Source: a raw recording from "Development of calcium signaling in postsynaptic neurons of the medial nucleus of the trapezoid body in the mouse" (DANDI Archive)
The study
The authors image calcium in neurons of the medial nucleus of the trapezoid body (MNTB), an auditory brainstem relay in which each neuron is driven by a giant glutamatergic synapse, the calyx of Held. Slices come from mice aged one day to three weeks, spanning hearing onset at about day 12, and receive transmitter receptor agonists or trains of electrical stimuli.

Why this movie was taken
It is one of many recordings across ages and stimuli, not chosen for what it shows. AMPA, an agonist of AMPA-type glutamate receptors, is applied to a slice from a male mouse at postnatal day 21; application time and dose are not stored. Widefield GCaMP fluorescence, brighter when calcium rises. Left: fluorescence at fixed contrast, not bleach-corrected. Right: dF/F against the first 40 s, smoothed, roughly bleach-corrected, background not subtracted; dark grey is no change, black -10.9%, white +32.7%. Every second raw frame, pixels binned 4x4; 100 frames, about 6 s apart, 0 to 595 s. Scale not recorded. Motion is not corrected: paired light and dark edges on the right suggest tissue movement, slowly darkening cells may be bleaching, and bands or uniform shifts may be optical.

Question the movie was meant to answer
Does calcium in MNTB neurons change when AMPA is applied at this age, and if so when and in which cells?

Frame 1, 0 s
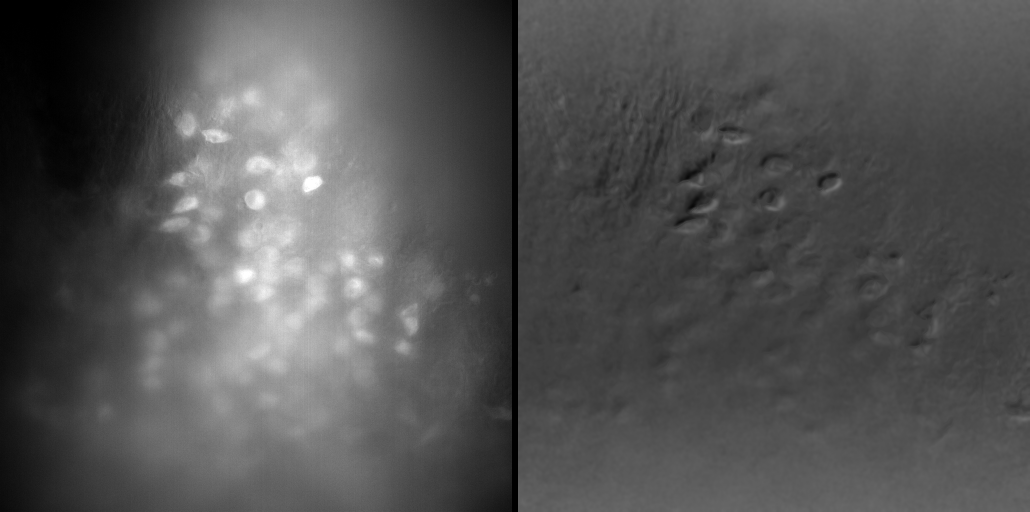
The MNTB principal neurons in this slice are compact, round to oval cells, each normally driven in the intact brainstem by one calyx of Held. Glutamate from the calyx opens AMPA receptors on the soma, and the resulting depolarization fires the cell one-for-one with its input; the neuron then sends glycinergic inhibition to other auditory nuclei. Bath AMPA bypasses the calyx. Calcium could then enter through calcium-permeable AMPA receptors, or through voltage-gated channels opened by depolarization, while pumps, exchangers and buffers oppose the rise. At P21, well after hearing onset, mature neurons have strong low-threshold potassium currents and, in other work, fast AMPA receptors poor in GluA2, so the size of the response is an open question.

For now the neurons appear to be at baseline. Dozens of somata show GCaMP fluorescence, sharp near the surface and blurred deeper down, and their unequal brightness probably reflects expression and depth, although a very bright, filled soma could also be a damaged cell with high calcium. No soma brightens as a whole in dF/F; the paired light and dark rims on cells and the streaked, probably fibre-rich tissue beside them indicate slight slice movement rather than calcium signals.

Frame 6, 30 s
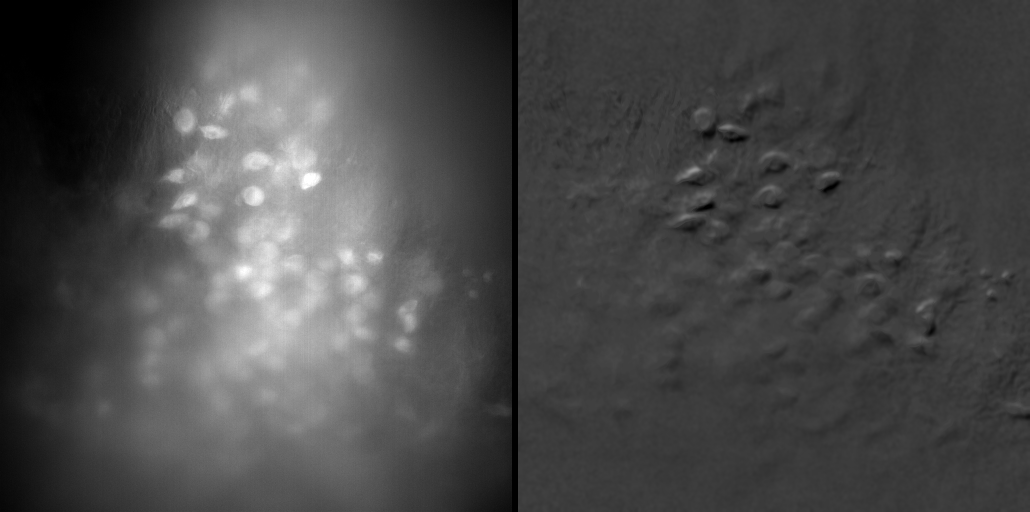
The MNTB neurons still appear to be at rest, with no sustained calcium rise that could be called an AMPA response. Sharp surface somata keep much the same fluorescence while they and the neighbouring streaked tissue shift slightly together. Their light and dark rims reverse sides by 30 s, as expected when the slice drifts through its average baseline position; calcium entering a neuron should instead brighten its soma as a whole.

One blurred soma in the middle of the nucleus does this briefly. It brightens within one frame at 18 s, by nearly 3% of the light at that spot, and has faded by 30 s while its surroundings are subtracted. That is probably a short spontaneous calcium transient, since bursts of firing or release from stores can load a soma this fast, though a focus flicker during the small shift at 18 s cannot be fully excluded.

A single transient in one cell is not what a bath agonist should produce, so the agonist has probably not reached these cells. This whole interval also belongs to the 40 s reference, so a steady calcium elevation already present would be hidden in dF/F.

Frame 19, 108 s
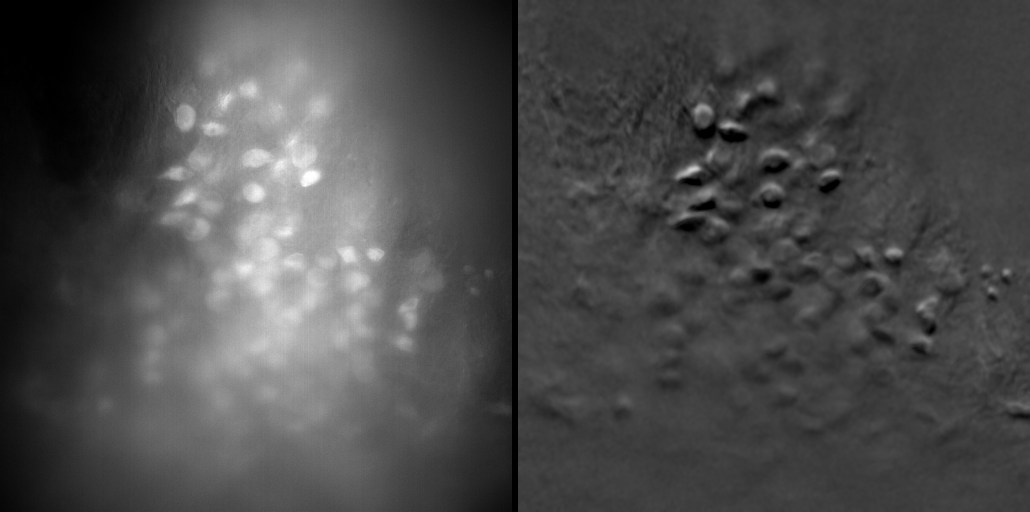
The MNTB neurons still show no population-wide calcium rise that stands apart from slice movement. They are nearly unchanged through 54 s. From about 72 s the slice drifts steadily in one direction, so by 108 s almost every sharp soma, and the fibre-rich tissue beside them, carries a strong light rim on the leading side and a dark one behind.

Focus is probably shifting too: one bright soma in the middle of the nucleus dims and blurs, while some neighbours become clearer. A few cells, notably an oval soma at the edge of the group and a small one farther along the nucleus, look lighter across much of their body by 84 to 108 s. This could be an early, modest calcium rise, but displacement and refocusing could produce it as well.

The drift could come from a change in perfusion flow, or from tissue swelling as ions and water enter depolarized cells. The second is a guess, so the drift does not date AMPA's arrival.

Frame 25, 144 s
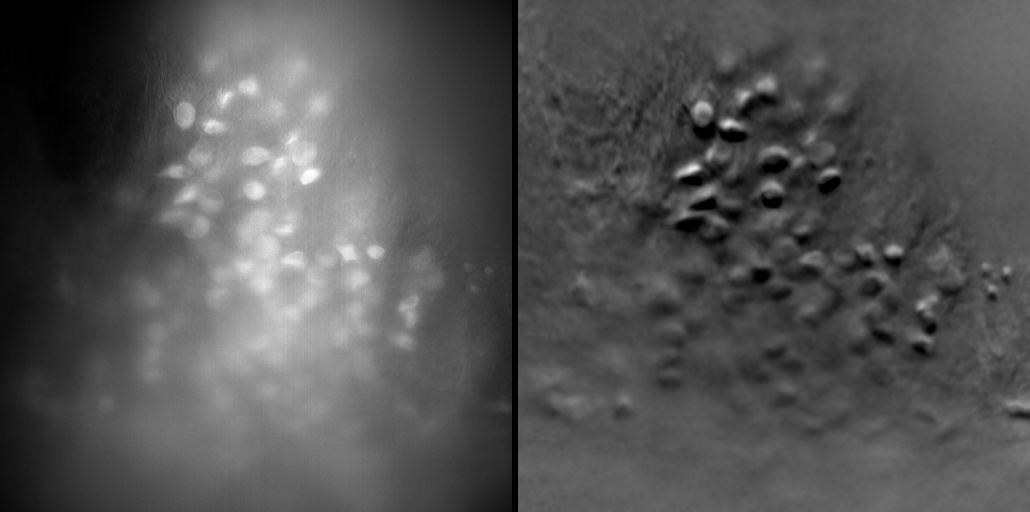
At 144 s several MNTB neurons take up calcium together, the first change here that looks like a response to AMPA. Until 138 s nothing separates from the slow drift. Then, within one frame, a narrow soma beside the oval edge cell, one in the middle of the nucleus and one at the top of the upper group brighten across their whole bodies, by about 1.5 to 3.5% of the local light above their surroundings, while a blurred soma on the side of the streaked tissue starts to rise. Neighbours show only their old light and dark rims, and the cells do not sharpen on average, so refocusing is an unlikely cause. Agonist-opened AMPA receptors could admit calcium directly, or depolarize the cells enough to open voltage-gated channels.

The field lightens as well, including fibre-rich tissue and the margin without visible cells. The earlier lightening at 114 s was confined mostly to the outer bands of the image and reversed at once, so it was optical. The one at 144 s also reaches the middle of the field, so part of it could be calcium in neuropil and in unfocused cells. Four other AMPA recordings of this dataset, at P7, P14 and P21, also begin to brighten between about 144 and 168 s. The drug was therefore probably applied shortly before this on a fixed schedule, although a solution change alone cannot be excluded without a vehicle recording.

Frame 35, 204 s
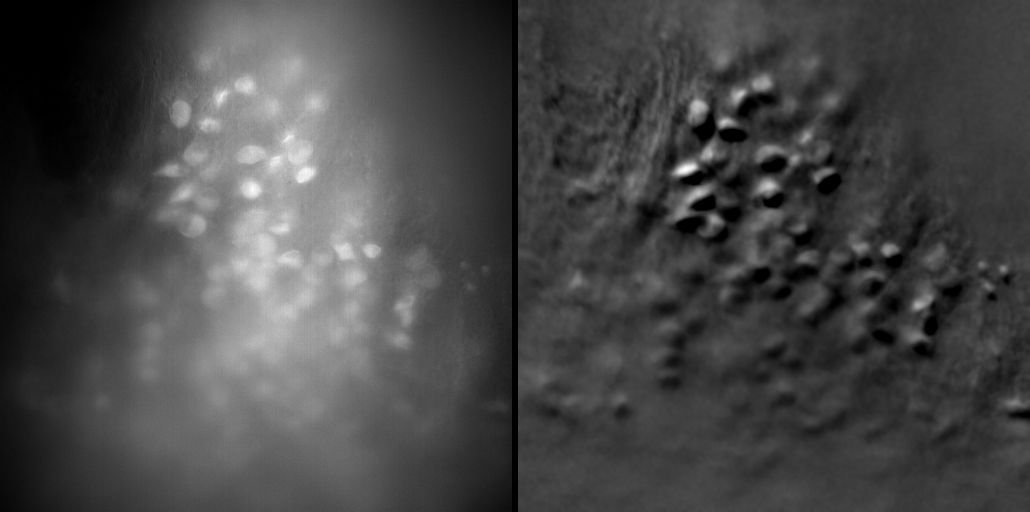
The neurons that began to fill at 144 s reach their peak, and a second set joins late. About seven somata, spread through the upper group, the middle of the nucleus and the blurred tissue toward the streaks, climb 1 to 5% of the local light by about 156 to 170 s. They part ways afterwards: the narrow soma beside the oval edge cell is back to its starting level by about 174 s, the mid-nucleus soma declines slowly, and the blurred one near the streaks stays high. Different receptor numbers, calcium buffering and pumping could set such different decays.

From about 180 s two somata that had not joined, the bright round cell in the centre of the upper group and a rounded one at its lower edge, rise over some 20 s and begin to fall. Such late single-cell rises are harder to pin on AMPA; slow diffusion into the slice or a delayed loss of calcium control are guesses.

The whole field, including fibres and margin, is brightest at about 156 to 180 s and has lost that gain by 204 s. A diffuse calcium rise that clears or desensitizes would look like this, but so might an optical effect of changing the solution. The slice also slides about a fifth of a soma width toward the streaked tissue, equally at both ends of the nucleus, which favours whole-slice movement over local swelling.

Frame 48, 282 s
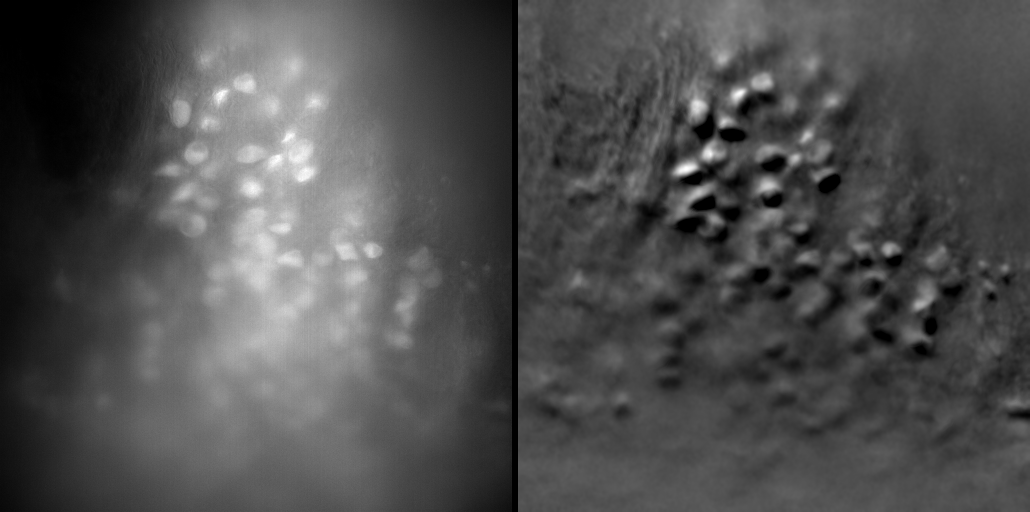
Two more MNTB neurons raise their calcium while the rest of the nucleus stays level. The rounded cell just beyond the oval edge soma brightens across its whole body from about 222 to 252 s, by 4 to 5% of the local light, and holds that level to 282 s. A larger rounded cell across the upper group rises by about 2% over nearly the same 25 s and eases only slightly. Both are plain whole-cell rises without a dark partner side, and the cells around them, equally exposed to any focus change, barely alter. Calcium entry therefore explains them better than refocusing.

A climb over tens of seconds is far slower than the calcium signal of single spikes. It would fit prolonged firing, sustained depolarization or release from stores, with entry outpacing the pumps; which of these operates is not visible. If AMPA arrived near 144 s, these cells lag it by well over a minute, so the link to the drug is only probable.

The slice does not come to rest. It eases back a little until 252 s, then steps toward the streaked tissue by 264 s, by about a sixth of a soma width. The brightness shifts at 270 and 282 s are strongest in the outer bands of the image and are probably optical.

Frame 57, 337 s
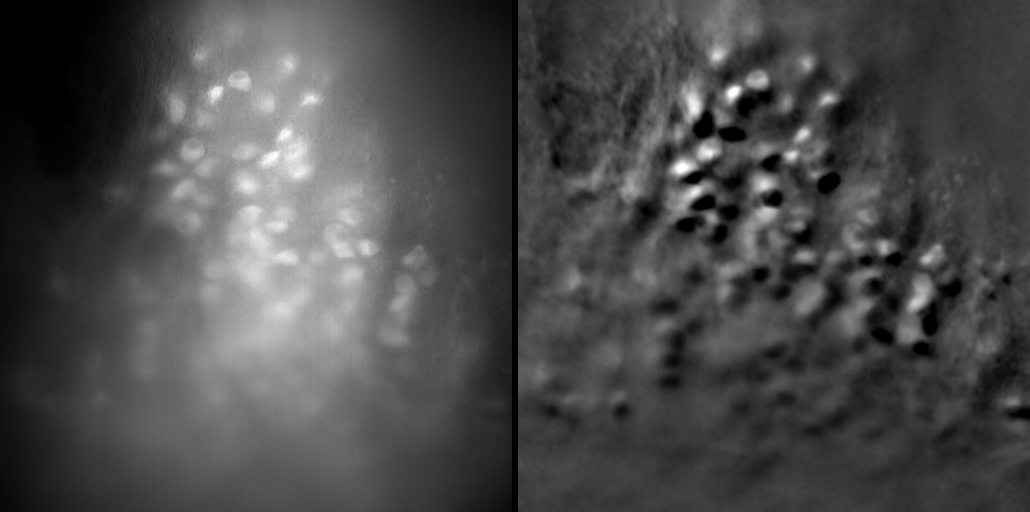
The slice is moving again, both sideways and in depth, and this now limits what can be said about calcium in the neurons. From about 288 s the somata shift together toward the streaked tissue. Several also change outline: the oval edge soma dims and loses its clean border, while ring-like cells emerge in the smaller group farther along the nucleus. A paler centre inside a brighter rim would fit GCaMP filling the cytoplasm but largely spared from the nucleus, seen as a new level of the cell enters focus. About as many somata dim as brighten, which is what refocusing does and shared calcium entry would not.

One blurred soma in the deeper middle of the nucleus stands apart. It gains nearly 2% of the local light above its surroundings between about 313 and 331 s and then starts to fall, with no matching dark patch beside it, so it probably had a calcium rise of its own, like the single cells before it.

The broad lightening of the middle of the nucleus, which peaks at about 319 to 325 s, is shared with the fibre-rich tissue and the cell-free margin at the same height in the field. It could be diffuse light from unfocused cells or an optical shift, and I would not count it as a second response.

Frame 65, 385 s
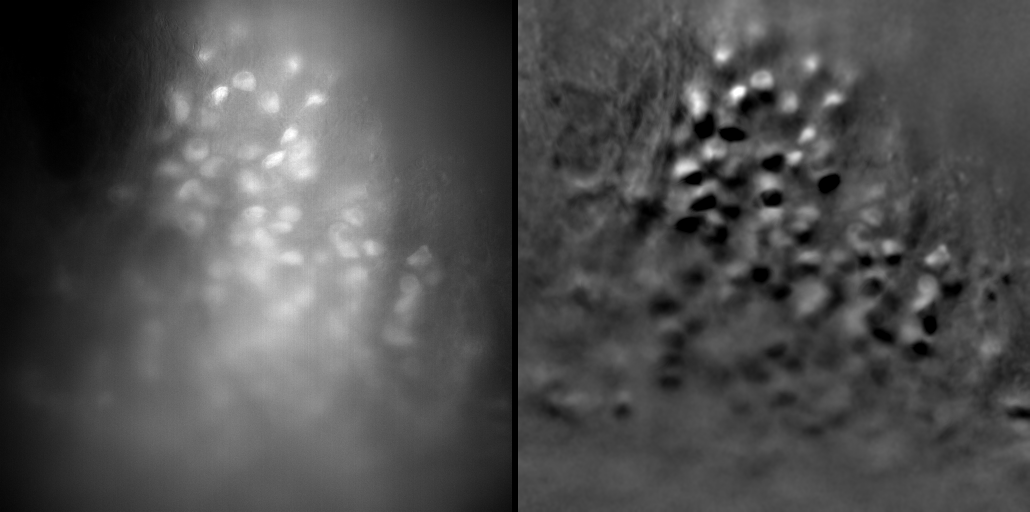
One MNTB neuron in the middle of the nucleus raises its calcium on its own. Its soma brightens as a whole from about 355 s to a peak near 379 s, by some 4% of the local light above its surroundings, then begins to decline, while the somata next to it hold their level. The rise starts before the slice moves appreciably. A slow climb and slower decay in a single cell point to prolonged activity or to calcium entry that the pumps take a minute or more to undo, rather than to one brief burst.

Nothing is shared across the nucleus at this time. The dimming around 361 to 367 s and the recovery after it extend into the cell-free margin, so they are probably optical rather than calcium leaving and re-entering cells.

From about 373 s the whole slice glides away from the streaked tissue, a few frames at a time, and has moved by roughly a fifth of a soma width by 385 s. The depth in focus changes too: a ring-like soma near the streaks blurs and dims, while a rounded one in the upper group becomes clearer. Those opposite changes in neighbouring cells fit refocusing better than calcium.

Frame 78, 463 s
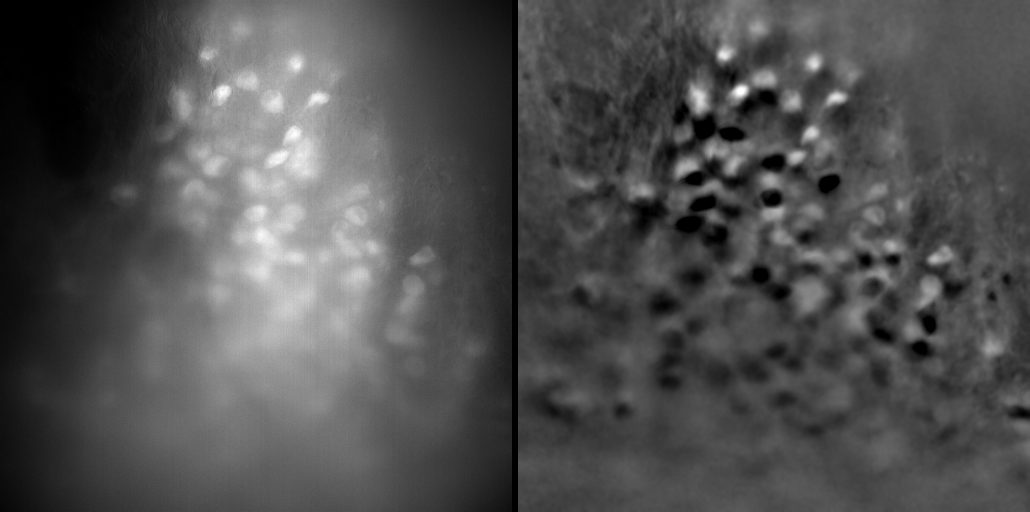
MNTB neurons now raise calcium one after another, each on its own schedule. Two somata, one in the lower part of the upper group and one toward the far end, brighten as a whole from about 397 to 421 s by 3 to 4% of the local light and then fade over roughly a minute. The isolated soma beside the streaked tissue follows, gaining more than 5% between about 409 and 433 s and staying high to 463 s. From 433 s a rounded cell of the upper group rises by about 6%, and several blurred cells in the middle of the nucleus gain 1 to 3%. Each begins from a flat or slowly drifting baseline and takes 20 to 30 s to climb, while other cells at the same depth do not change. Focus shifts add to some of these changes but do not explain the brief peaks.

Such staggered, slow rises differ from the joint onset at 144 s. They could reflect AMPA reaching deeper cells, cells losing control of calcium after long depolarization, or activity unrelated to the drug; the movie cannot decide.

The slice keeps gliding away from the streaked tissue until about 415 s, springs back by 427 s by about a third of a soma width, then creeps away again. A large rounded soma of the upper group dims as it leaves focus.

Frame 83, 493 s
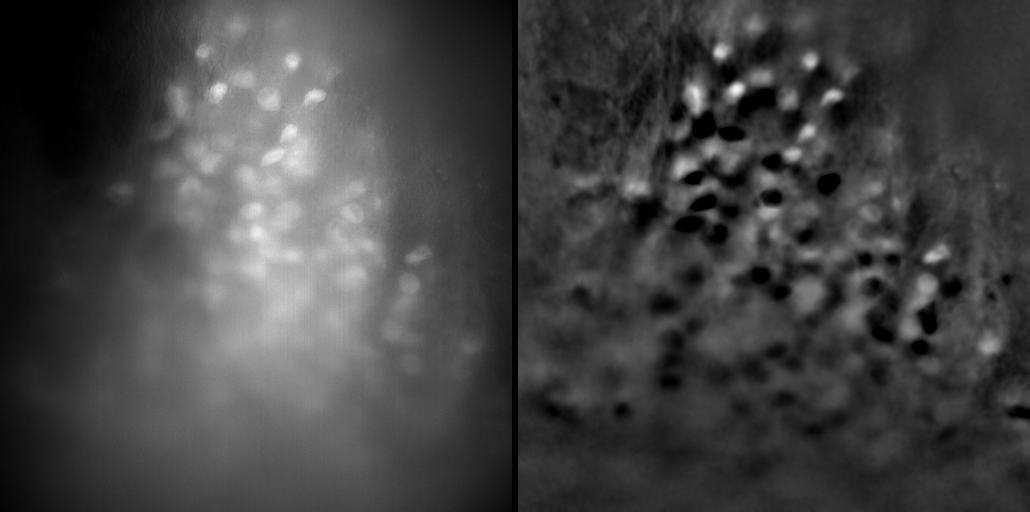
The run of single-cell calcium rises thins out but does not stop. One soma in the small group at the far end brightens from about 469 to 487 s, by close to 2% of the local light, and holds, while the cells that rose before 463 s keep part of their elevation or sink slowly, as expected when pumps and exchangers work against a lingering load. No rise is shared across the nucleus.

The slice creeps away from the streaked tissue until about 475 s, then the whole of it steps back by 487 s, about a quarter of a soma width, and settles. Somata at both ends of the nucleus move together, so their dark trailing sides broaden and merge in the upper group. Among the cells at the far end, the light patches lengthen into a band. Most of this follows displacement of bright cells over their old positions.

The dimming at 487 to 493 s reaches the cell-free margin and is strongest in the outer bands of the image, so it is probably optical and not a shared fall in calcium. If AMPA is still in the bath, desensitized receptors or calcium-limited entry would explain why the nucleus as a whole stays level while a few cells change.

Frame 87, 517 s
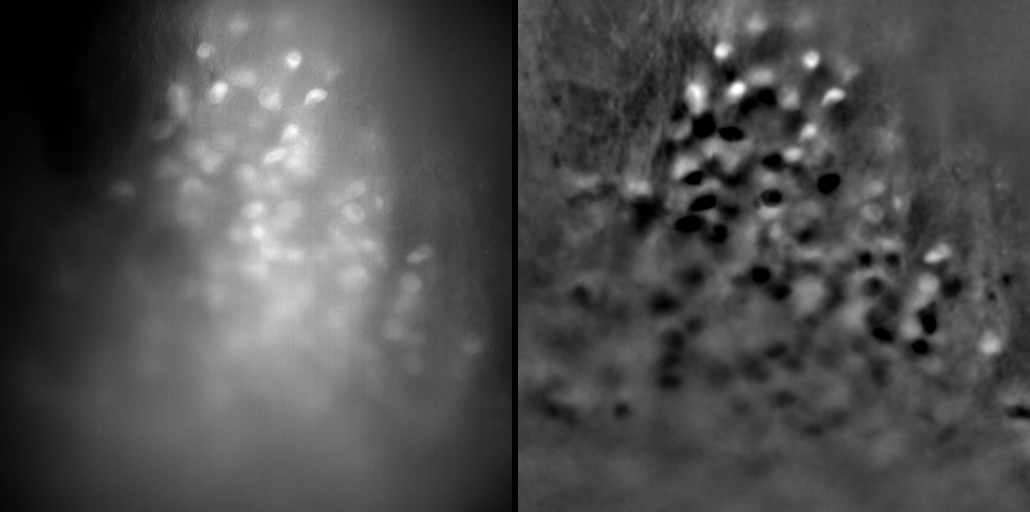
One more soma, in the middle of the nucleus, begins a calcium rise while its neighbours stay level. It has been creeping upward and steepens from about 499 s, gaining around 2% of the local light above its surroundings by 517 s and still climbing. The slice has nearly settled after its last step, so the cells at both ends of the nucleus keep the same light and dark sides, and movement does not explain why only this cell gains. The slow slope resembles the earlier single-cell rises, with entry or release slightly outpacing the pumps.

The isolated soma beside the streaked tissue stays light without rising further. The slight lightening at 517 s extends into tissue without visible cells and is strongest in the outer bands, so it is probably optical rather than calcium entering neurons.

This quiet stretch makes a large, abrupt calcium influx across the nucleus unlikely within these 24 s. It says less about a slow or steady elevation: desensitized receptors, or entry balanced by pumps and exchangers, could leave calcium at a constant level, hard to tell from the lasting displacement and refocusing of the cells.

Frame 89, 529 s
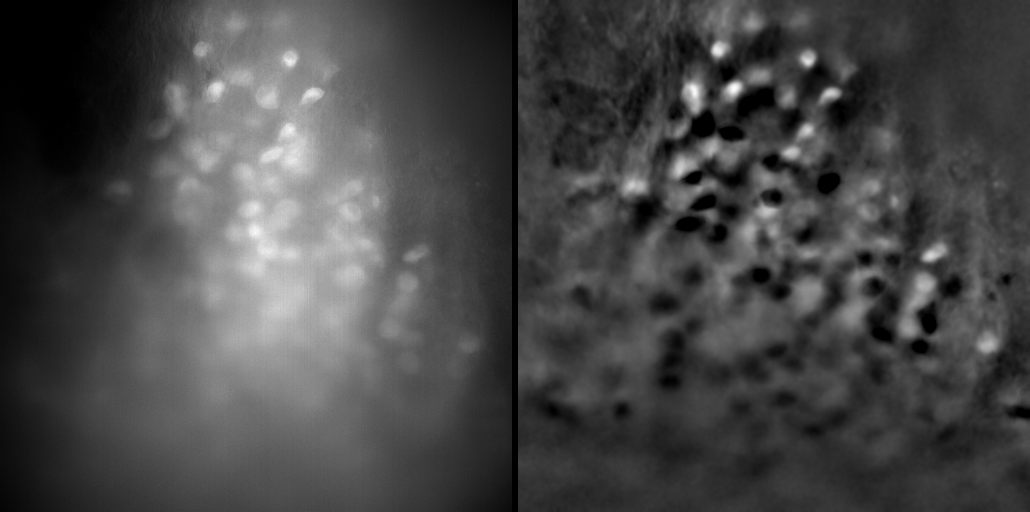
The soma in the middle of the nucleus goes on gaining calcium, by roughly another 1% of the local light to 529 s, while the others stay level. A climb that now spans half a minute is too slow for a single burst of spikes and fits a small, lasting imbalance between calcium entry or release and its removal in that one cell. No rise is shared across the nucleus.

The slice resumes a slow sideways creep toward the streaked tissue. The sharp somata move together by a fraction of a cell width between 517 and 529 s, at both ends of the nucleus. The dimming at 529 s also covers the cell-free margin and is strongest in the outer bands, so it is probably optical rather than calcium being cleared.

While the light somata move, the dark patches beside them stay where they were. That fits places where bright cells sat during the baseline and have since moved or left focus, so these patches do not report low calcium in any neuron. Light patches likewise often mark cells in new positions. Calcium is better judged from whether a moving soma brightens against its own surroundings, and by that measure only this one cell clearly changes here.

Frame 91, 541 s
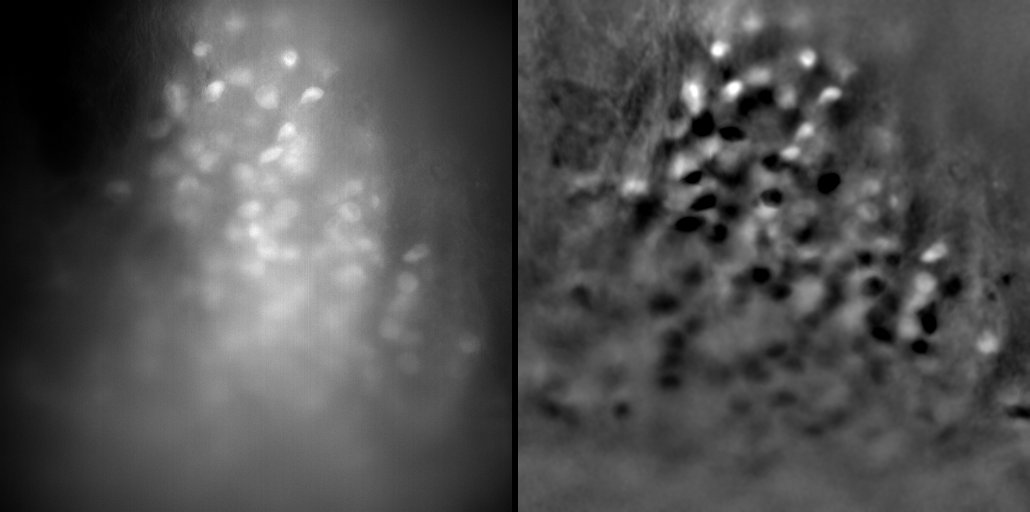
The rise in the mid-nucleus soma levels off at about 535 s, and no other MNTB neuron clearly changes between 529 and 541 s. The cell holds most of its gain, so its calcium entry and removal are roughly in balance again at a higher level. The slice has settled: sharp somata at both ends of the nucleus keep their positions and brightness, and the vacated dark patches beside them keep their shape.

The largest change over the field is a broad lightening at 541 s in the deep, blurred part of the nucleus and in the tissue beyond it. Out-of-focus neurons filling with calcium could produce a diffuse glow like this. However, the lightening comes up within one frame in the outer bands of the image, at both edges alike and in tissue without visible cells, while the middle of the field stays level. It is therefore probably optical.

A renewed AMPA effect across the nucleus should raise the well-focused somata too, and these do not climb together. A steady, low plateau in the neurons remains possible, but the frames give no sign of one beyond the few cells that rose individually.

